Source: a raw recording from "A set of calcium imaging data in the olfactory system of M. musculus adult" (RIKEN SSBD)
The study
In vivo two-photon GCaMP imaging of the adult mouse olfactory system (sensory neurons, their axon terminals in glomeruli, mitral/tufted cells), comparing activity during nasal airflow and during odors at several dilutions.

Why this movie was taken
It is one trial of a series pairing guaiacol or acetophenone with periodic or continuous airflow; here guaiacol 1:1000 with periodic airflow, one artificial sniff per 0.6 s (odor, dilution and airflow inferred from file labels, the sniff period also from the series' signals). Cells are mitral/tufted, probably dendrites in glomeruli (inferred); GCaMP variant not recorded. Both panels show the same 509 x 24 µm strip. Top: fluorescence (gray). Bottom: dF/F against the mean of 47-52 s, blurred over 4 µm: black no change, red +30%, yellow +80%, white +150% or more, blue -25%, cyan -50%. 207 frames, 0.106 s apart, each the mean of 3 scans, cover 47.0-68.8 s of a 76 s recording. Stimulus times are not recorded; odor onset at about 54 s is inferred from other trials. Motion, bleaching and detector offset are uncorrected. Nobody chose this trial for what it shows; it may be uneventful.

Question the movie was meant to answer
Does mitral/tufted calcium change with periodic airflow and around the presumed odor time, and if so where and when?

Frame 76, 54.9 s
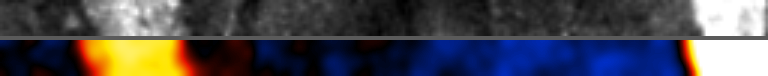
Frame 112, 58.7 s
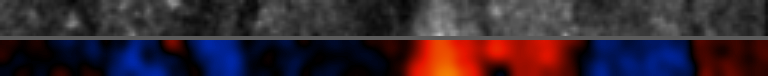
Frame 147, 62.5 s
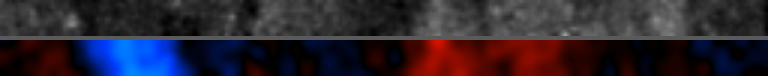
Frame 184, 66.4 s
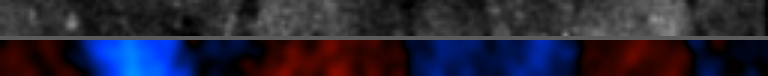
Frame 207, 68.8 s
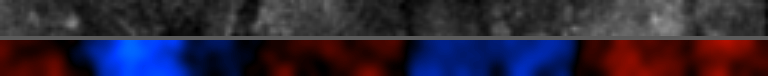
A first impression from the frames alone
One strong responder drops below baseline and loses sniff pacing when the odor drive ends, and the suppression deepens for seconds. The frames and kymograph show the patch still pulsing on each sniff until about 60.1 s. It then steps down to about 26-28% below average with almost no pacing. The blue in the kymograph is deepest at about 62.5-65 s, seconds after the drop, so this is not just sensor decay to a floor. Faded odor pulses had still been riding on troughs about 14% below average, so the odor was probably supporting activity over a suppression already building underneath. Adapted sensory neurons, presynaptic (GABA-B) inhibition or a slow intrinsic after-current could each do this. Loss of mechanical as well as tonic drive favors lost input, but that is inference.

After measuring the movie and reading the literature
One odor-driven patch goes quiet after the odor
When a roughly six-second odor ends, one strongly driven patch of mouse olfactory bulb falls within about a second to a dim plateau and, in both trials with artificial sniffs, loses about nine tenths of its sniff rhythm for some four seconds, while a neighboring patch driven by the same odor regains its rhythm within about 1.5 s.

First, what could not be tested: no sensory-terminal or glutamate imaging, drug, no-odor trial, stimulus log or second animal is available. The event is seen; its cause is not.

Mitral/tufted dendrites in this strip show a resting calcium level and a pulse on each artificial sniff without odor. Elsewhere, resting glomerular activity depends on sensory firing and airflow (PMC13116878).

The first reader saw one strongly driven patch drop below baseline and lose its sniff rhythm when guaiacol stopped. That is right. The last odor pulse peaks at 60.14 s; within about a second the patch lies 29% below its pre-odor mean, and until about 65 s sniff amplitude is a tenth of normal (2 of 2 periodic guaiacol trials). Mean and pacing then return together at about the old phase, incompletely by 68.8 s. Under continuous airflow the tonic level falls likewise (1 of 1), so interrupted sniffing is not needed.

The patch is the extreme of a range. Neighbor Q1, driven about as hard, undershoots once and then paces normally (2 of 2). Strip R, driven hardest, keeps 0.64 and 0.22 of its pacing.

'Deepens for seconds' is not supported. After an exponential decay of 0.22-0.29 s the patch is flat within about 1%; plateau slopes are negative but not significant in three guaiacol trials. The patch ends near the same display level in six of six trials (0.060-0.065), suggesting a floor, but the estimated black level differs between movies (0.21-0.28), so this is not proof. Late-odor troughs in the main movie (-19.1, -19.5%) come near those predicted by decay to the floor (-21.9, -22.8%); movie 30 fits less well. Tonic activity had probably mostly gone before odor end, as the reader guessed, but the model borrows its constants from the same trial.

With acetophenone 1:100 the patch sinks during the odor and stays down to the end (3 of 3). There the Q strips, weakly excited, lose all pacing (2 of 2 periodic trials). Excitation strength does not predict silence in this strip.

I favor lost input (about 55%): tonic and phasic drive go and return together, and odor pulses had faded in this patch. Presynaptic inhibition would look the same (about 28%). The nearest opened paper, PMC8059884, links mitral/tufted suppression with reduced glutamate; what may remain new is the post-odor loss of air-driven pacing. In PMC7198493 normal sensory neurons kept firing where mutants were silenced, which counts against easy silencing. The probable source, Iwata et al. 2017, was unreadable and may plot this.

Averaging three scans and blurring act on all strips alike and cannot produce a loss in one strip. All six movies show one field, apparently one animal.

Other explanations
1. Presynaptic (GABA-B/D2) or other intraglomerular inhibition (about 28%). For: removes tonic and phasic drive within one glomerulus. Against, weakly: Q1 is driven hard without it; several seconds is long for GABA-B (established knowledge). Untested.
2. Intrinsic mitral/tufted after-current (about 8%). For: follows strong excitation. Against: in acetophenone Q1/Q2 lose pacing (ratio 0.00-0.01 in 2 of 2 periodic movies) after a weak peak (+21 to +42%), so strong excitation is not required for silence here; that is another odor and may be another mechanism.
3. Lateral inhibition from other glomeruli (about 6% for guaiacol). For: E and P2 dip during guaiacol, and P2 keeps only 0.59 and 0.86 of its pacing afterwards. Against: the imaged neighbors are near baseline while the patch is silent; unimaged ones are unknown.
4. Sensor decay, bleaching, motion or focus as the whole cause (about 3%). Sensor decay gives the shape of the first second and the apparent deepening, but not a level below the pre-odor mean for seconds. Recovery and a steady strip C speak against bleaching and focus; shifts are sub-pixel.

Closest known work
Nearest: PMC8059884 (opened, passages): glutamate and calcium imaged in the same mouse glomeruli; overt suppression of mitral/tufted calcium often or nearly always comes with reduced glutamate, attributed to reduced excitatory drive. Same: suppression below baseline read as lost drive. Left as new, at most: in this strip, loss of air-driven pacing after an excitatory response, with slow joint recovery; its suppressive window ends 500 ms after odor offset.
PMC13116878 (opened): resting glomerular activity depends on sensory firing and nasal airflow. Differs: drive removed by plug or ablation, not by odor.
PMC4585128 (opened): 30 s odor lowers later glomerular odor responses for minutes, mainly peripheral. Differs: no test of resting level or sniff pacing in the passages read.
PMC7198493 (opened): sensory neurons without OMP are silenced by repeated odor or mechanical stimuli. Differs: mutant cells in slices; heterozygous cells kept firing, which counts against easy silencing of normal neurons.
PMC6597857 (opened): artificial inhalation imaging; inhalation-linked suppression and clean-air responses rare at 0.25 Hz.
PMC5719977, PMC3610170, PMC4219419, PMC8369031, PMC7378796, PMC3432043, PMC8092659 (passages read): adaptation, sniff locking or dynamics; no matching result in the passages read.

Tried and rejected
Slow deepening as a separate process: not significant once the decay tail is left out, though all three slopes are negative. A six-trial shared absolute floor as proof of silence: downgraded, because estimated black level differs between movies. 'Confined to one patch': narrowed, because R is also partly suppressed and Q1 undershoots. 'Strong excitation predicts silence': contradicted by Q1 and R in guaiacol and Q in acetophenone. Motion, bleaching, saturation, repeated frames. Averaging or excerpting: each frame is the mean of 3 scans with 4 um blur, about six frames per sniff; this damps every strip alike and cannot remove pacing from one strip while Q1 keeps it. dF/F without offset subtraction understates fractional falls. The excerpt ends at 68.8 s, so full recovery is not seen. Gray-panel percentages (-65 to -70%) were not used because the black level is clipped. Odor onset and end are inferred from signals.

